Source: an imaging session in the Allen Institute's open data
# One familiar picture lets the VIP cells of two visual areas switch on

Familiar pictures are known to quieten the VIP interneurons of mouse visual cortex. In this mouse, eight equally familiar pictures did so very unequally. Four held the cells close to silence. Under one of the others, nearly every recorded VIP cell in two visual areas climbed for about four seconds and then, on average, stayed active until the picture was replaced. The preference held whether the mouse ran or stood still. And the picture that left the cells most active was one whose arrival the mouse almost never reported.

## The cells and the experiment

VIP cells, named for the vasoactive intestinal peptide they contain, are inhibitory neurons that mainly inhibit other inhibitory neurons. Their chief targets are somatostatin cells, which restrain the dendrites of excitatory pyramidal cells and also inhibit VIP cells in return. When VIP cells gain the upper hand, pyramidal cells are thought to become more responsive. Other work shows that running recruits VIP cells, that high-contrast patterns suppress them, and that weak patterns can drive them (Millman and colleagues, eLife, 2020). Only VIP cells were recorded here, so every statement below about their partners is an inference.

The Allen Institute imaged calcium, a slow proxy for firing, in 27 VIP cells of a 167-day-old female mouse, about nine times a second. Fourteen lay 150 µm deep in primary visual cortex (V1). Thirteen lay in the neighbouring lateromedial area (LM), eight at 150 µm and five at 225 µm; two of these may be branches rather than cell bodies.

For an hour the mouse, free to run on a disc, watched a natural picture flash for 250 ms every 750 ms, with grey in between. The picture repeated, typically for about ten seconds, and then changed. Licking at a change earned water, and licking early postponed the change. The mouse had seen these eight pictures in 35 earlier sessions, but this was the first session in which flashes were occasionally omitted. Five minutes of grey screen preceded and followed the task, and a 30-second film then played ten times. The mouse reported 60 of 122 changes in the first 35 minutes. It then largely gave up, reporting 7 of 144, and spent much of the remaining time running.

Activity is given in noise units: brightness above a cell's resting level, divided by its frame-to-frame noise. A quiet cell reads about 0.2. Eight cells doubled or halved in resting brightness over the hour, probably as the focus drifted, so comparisons between cells are approximate. The pictures are lettered A to H, from most to least VIP activity.

## Nearly all the cells favour the same picture

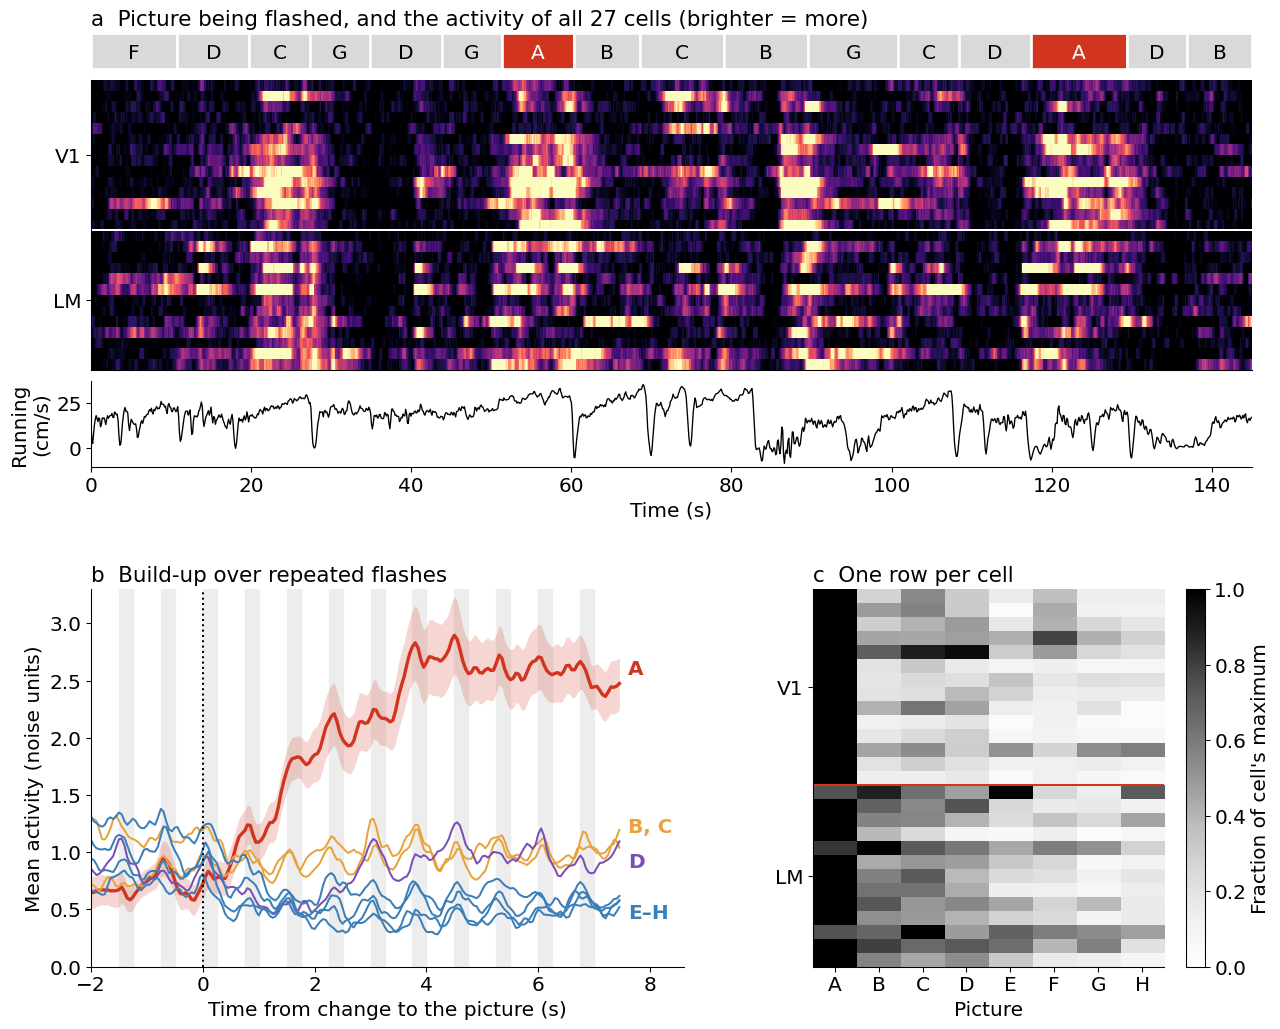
The top panel shows a sample of the task. The cells tended to become active together, in episodes lasting seconds. Such episodes occurred under several pictures, but 15 of the 20 strongest of the session's 272 picture sequences belonged to picture A (number 62 in the institute's collection).

From the fourth to the twelfth flash of a sequence, the population averaged 2.3 units under A, 0.85 to 0.96 under B, C and D, and 0.34 to 0.55 under E to H. For the median cell, the difference between A and H was about as large as its whole resting brightness. Activity depended on the picture in 26 of 27 cells, and A came first in 24: all 14 in V1 and 10 of 13 in LM. Shuffling the pictures produced that much agreement less than 1% of the time. The preference survived the mouse's loss of interest, holding in 24 cells before it and 21 after. V1 and LM ordered the eight pictures almost identically (rank correlation 0.90).

The mouse did run faster under A, but running does not explain the preference. When it stood still and did not lick, A gave 1.3 units and the others 0.1 to 0.6. When it ran, A gave 3.0 and the others 0.6 to 1.4. Picture identity predicted 39% of the variation in this settled level from sequence to sequence, running and pupil size 18%, and the two together 54%. The picture owed its lead to A, and flash by flash over the whole task the two were nearly level (21% and 17%). Pupil size, eyelid opening and brain movement were unremarkable under A, and the tissue around the cells showed only about a twentieth of the effect.

So these cells have minor preferences of their own but largely share one measure of the stimulus. Lying close together, they presumably saw much the same part of each picture. The shared measure may be how strongly that part drives the surrounding cortex, and through it the somatostatin cells. On that reading A is a weak stimulus that recruits little inhibition. This is a guess, because the pictures themselves were not available for measuring contrast.

## The response takes several flashes to build

The first flash of A did almost nothing. The population stood at 0.7 units before the change and 0.8 during the first flash cycle. It reached 1.4 on the second, 1.8 on the third and 2.5 on the sixth, and it stayed up through the grey intervals. It was halfway there after 1.6 seconds in both areas. When another picture replaced A, half the fall was over in about 0.7 seconds, so the slow rise is unlikely to be just the sluggishness of the calcium signal.

Some cells joined earlier than others. Among the 18 that rose by more than one unit, the earliest reached its halfway point at about 1.0 second and the latest at about 3.4. The order was only partly repeatable (rank correlation about 0.5 between random halves of the sequences).

A much smaller rhythm rode on these slow levels. Eighteen cells followed the flash cycle, and 15 of them peaked within 0.1 second of picture onset, having risen during the preceding grey. This is the known pattern for familiar pictures: VIP cells ramp up between flashes and each flash cuts them off (Garrett and colleagues, eLife, 2020). Even flashes of A cut off twelve cells, but they lifted four others, so A may supply some excitation too. Averaged over pictures, the change itself hardly moved the cells, and none was excited by reward.

VIP cells are known to grow more active over seconds of steady high-contrast stimulation while most somatostatin cells fade (Heintz and colleagues, Nature Communications, 2022). If the same happens under A, mutual inhibition could produce the build-up. As somatostatin cells weaken, the most excitable VIP cells would escape first, weaken them further and free the rest. Inhibition left over from the previous picture could also contribute to the delay.

## The pictures that quieten VIP cells are the ones the mouse reacts to

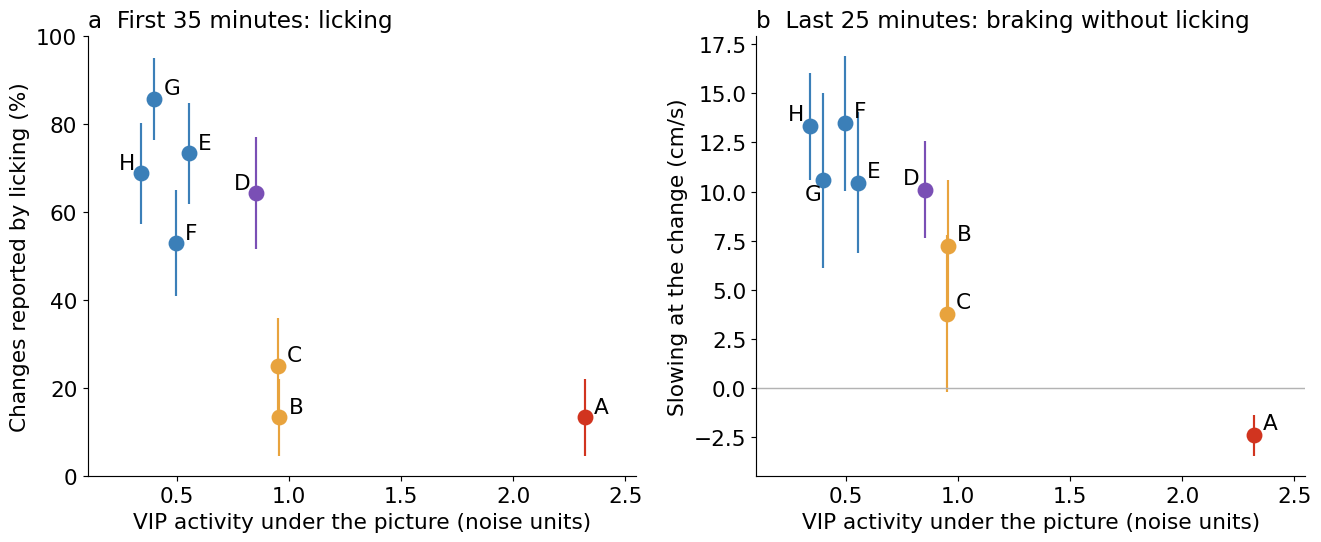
While it was working, the mouse licked for 43 of 62 changes to pictures E to H (69%). It licked for only 8 of 46 changes to A, B or C (17%), including 2 of 15 to A. That is no better than guessing, for it also licked on 4 of 19 test trials with no change. Across the eight pictures, more VIP activity went with fewer reports (rank correlation −0.83, p = 0.017). Drinking could itself lower VIP activity, and the relation was weaker when activity was taken only from the late, mostly unrewarded period (−0.69, p = 0.06). Licking alone is therefore only suggestive.

The legs supplied a second test. After the mouse had given up licking, it still braked when the picture changed. Changes to E to H slowed it by 12 cm/s on average, with half the slowing complete in about 0.2 seconds. Changes to A did not slow it at all. Over 73 changes met while running and without a lick, the pictures with the least VIP activity drew the hardest braking (rank correlation −0.90, p = 0.005). The relation was equally strong when VIP activity was taken only from moments of standing still.

The VIP plateau cannot be what made the mouse miss a change, because it developed after the moment for braking or licking had passed. Nor did VIP activity just before a change reliably separate hits from misses (p = 0.13), and the outgoing picture made no detectable difference. A common cause is more probable. A picture that strikes the visual system hard would both trigger a reaction and suppress VIP cells, and a weak one would do neither. The fit is imperfect: B was missed as often as A, with less than half the VIP activity.

## The response to a missing flash is uneven and depends on the picture

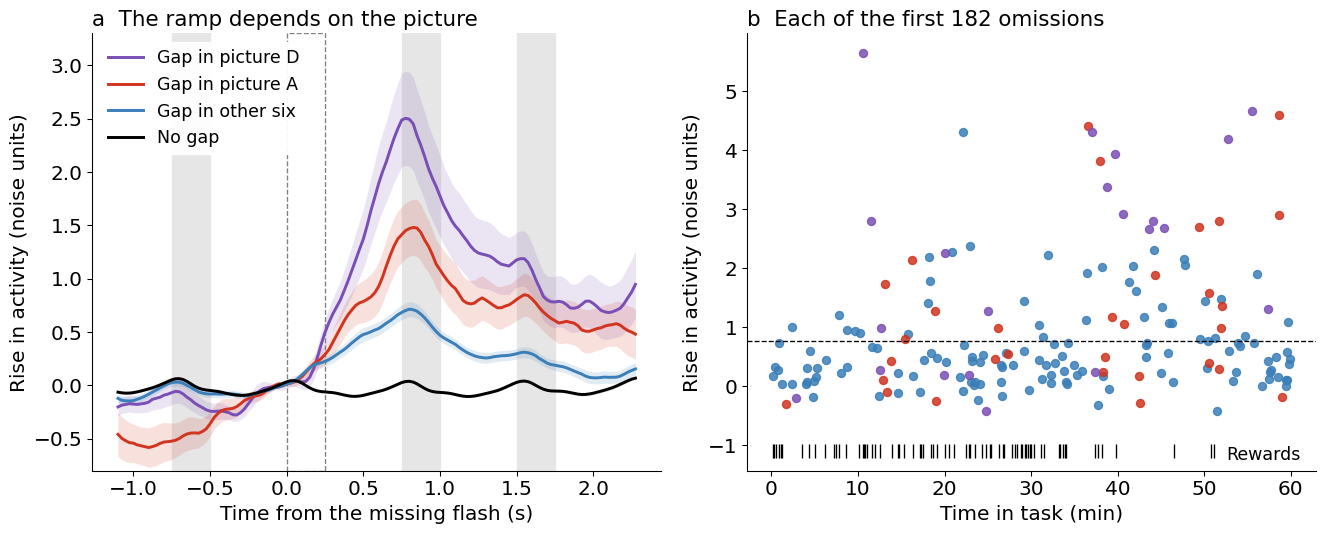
When a flash was left out, 24 of 27 cells kept rising through the gap. The rise averaged 0.9 units, was half complete at about 0.4 seconds in both areas, and peaked at 0.8 seconds, just as the next picture arrived. It occurred in a stationary mouse too.

That average is standard for this task, but it hides very uneven single events. Only 69 of 182 omissions (38%) exceeded the dashed line in the figure, which ordinary flashes crossed 5% of the time. The first ten omissions this mouse ever met should have been the most surprising. They gave just 0.2 units, not reliably more than ordinary flashes, though eight fell in pictures whose gaps drew smaller responses anyway. The response averaged 0.6 while the mouse was working, whether or not it had just licked, and 1.2 after it gave up. That growth need not be learning, because the mouse also ran more later on, and time and state cannot be separated here.

The picture mattered a great deal. Gaps in a sequence of D raised activity by 2.2 units (21 omissions), gaps in A by 1.2 (31), and gaps in the other six by 0.6 (130). The dependence remained after allowing for running, pupil, licking and time (p < 0.001). Under D the rise was 3.3 units in LM and 1.2 in V1. This was unexpected, because an analysis across many mice in this task describes the VIP omission response as carrying no information about the missing picture (iScience, 2025, 28:111728).

The missing picture was also the one just shown, so the ramp may be recovery from the last flash rather than an alarm at a broken rule. Electrical recordings in the same task support that view: cortical firing ramps straight through the moment of the missing flash (Science Advances, 2025, 11:eadv5651). D gave only middling activity while it kept flashing, so the steady level and the rebound are partly separate properties of a picture. One guess is that D supplies lingering excitation together with brief inhibition, and that a gap uncovers the excitation.

## When the flashes stop, the cells rise in a motionless mouse

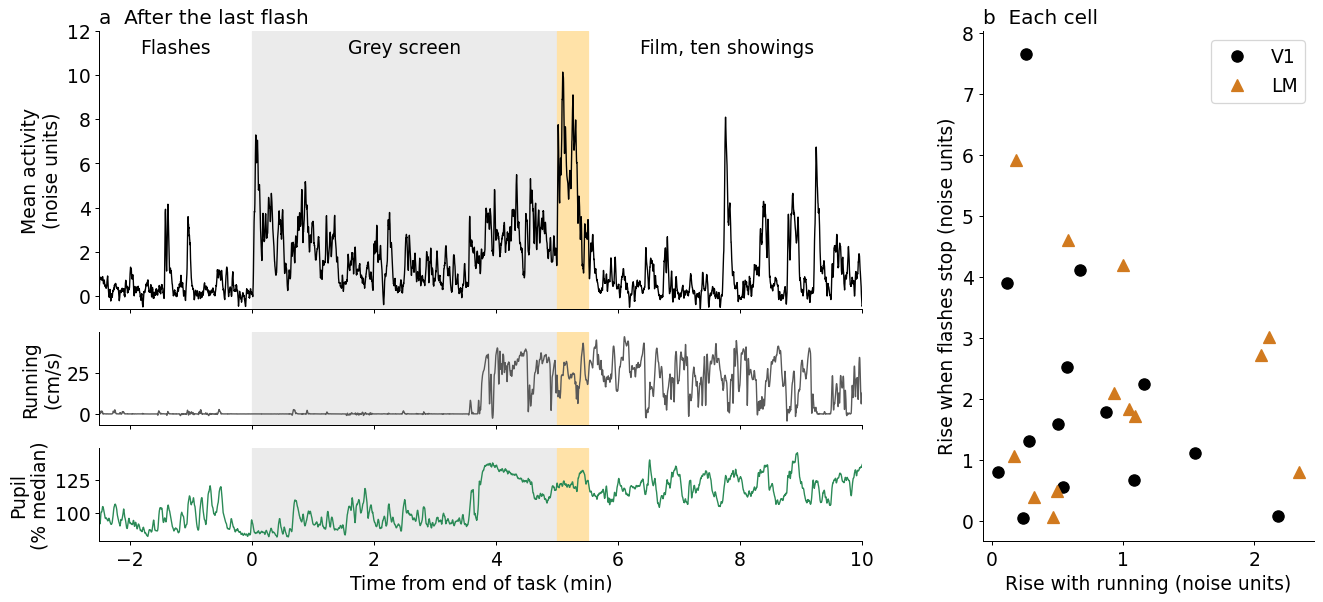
The end of the task, a single event, provided a natural control, because the mouse sat still on both sides of it. In still moments of the last two minutes of flashes, the population averaged 0.3 units. In still moments of the next two minutes, with only grey on the screen, it averaged 2.4. Mean pupil diameter differed by about 1%. Twenty-two cells rose by more than half a unit.

As in many single omissions, nothing happened at the moment the next flash was due. The rise began about two seconds after the last flash and reached 7 to 8 units at four seconds, while the pupil was narrowing. After a minute and a half, activity had settled at about 1.5 units. Cells with larger omission responses tended to rise more (rank correlation 0.48).

This is the most direct sign that the flashes had been holding the cells down, and that VIP cells can be very active without running or a widened pupil. Its timescale resembles the build-up under A, which suggests that A acts partly like a blank screen. Two observations limit that reading. The cells most lifted by A were only loosely those most lifted by grey. And on the grey screen before the task, the cells were active while the mouse ran but quiet in its 17 seconds of stillness. Grey alone may not suffice, and the surge may be partly a rebound from an hour of stimulation.

## Running lifts most cells, but by very different amounts

With the picture held constant, running raised activity in 24 of 27 cells and lowered it in none during the task. The median rise was 0.6 units and the largest 2.3. Cells kept their ranking between early and late running (rank correlation 0.72). Running added about three times as much under A as under E to H, as if it amplified whatever the picture allowed.

A cell's sensitivity to running did not predict its response when the flashes stopped (rank correlation 0.03; right panel above), though 27 cells cannot exclude a moderate link. One V1 cell gained 7.7 units from the grey screen and 0.3 from running. Another gained 0.1 from grey and 2.2 from running. The LM cell with the largest omission response was one of the three with no reliable running effect during the task. The cells may thus give different weights to two inputs, a movement signal and a visual brake. Different VIP subtypes could underlie this, but the recording cannot identify them.

Something further bound the two areas together. After picture, running, pupil and licking were accounted for, the V1 and LM populations still fluctuated together from flash to flash, with a correlation of 0.61 against less than 0.1 by chance. Connections between the areas, a shared neuromodulator or unmeasured movements could each produce this.

## A film excites the cells most on its first showing

The first showing of the film, shaded yellow in the last figure, drew more activity than any half-minute of the task. The population averaged 5.3 units, about twice its level while the mouse ran in front of the grey screen just before. The second showing gave 1.0 and the third 0.5, although the mouse ran faster during both (28 and 29 cm/s, against 23). For 26 of 27 cells the first showing was the strongest. Later showings held brief bursts of up to 8 units but never averaged more than 1.4, even when the pupil was as wide as in the first. Twelve cells continued to follow particular moments of the film.

No cell was indifferent to everything shown. The three that ignored omissions still distinguished among the pictures. The one that did not distinguish among pictures, in the deeper LM plane, was nearly silent for the whole task, at 0.25 units. It averaged 7.0 during the first showing of the film, and it also had bursts on the opening grey screen. Judged on the task alone, it would have seemed almost inactive.

Novel pictures are known to drive VIP cells where familiar ones suppress them (Garrett and colleagues, 2020). The drop after a single showing resembles that difference. It happened only once, however, and the film may not have been new to the mouse. The cells may have been responding to the abrupt arrival of moving scenes after five blank minutes.

## What this adds up to

In this one mouse, VIP cells in V1 and LM behaved largely like a shared, slowly moving level. The current picture set it, running raised it, and a pause in stimulation let it climb. If these cells disinhibit pyramidal cells as they do in other studies, the effect would be to turn cortical sensitivity up over a few seconds whenever the input is weak or absent, and down again when a strong, familiar picture arrives. That function is a hypothesis. It predicts that somatostatin cells should rank these eight pictures in roughly the opposite order, and that lowering the contrast of picture H should make it act like picture A.

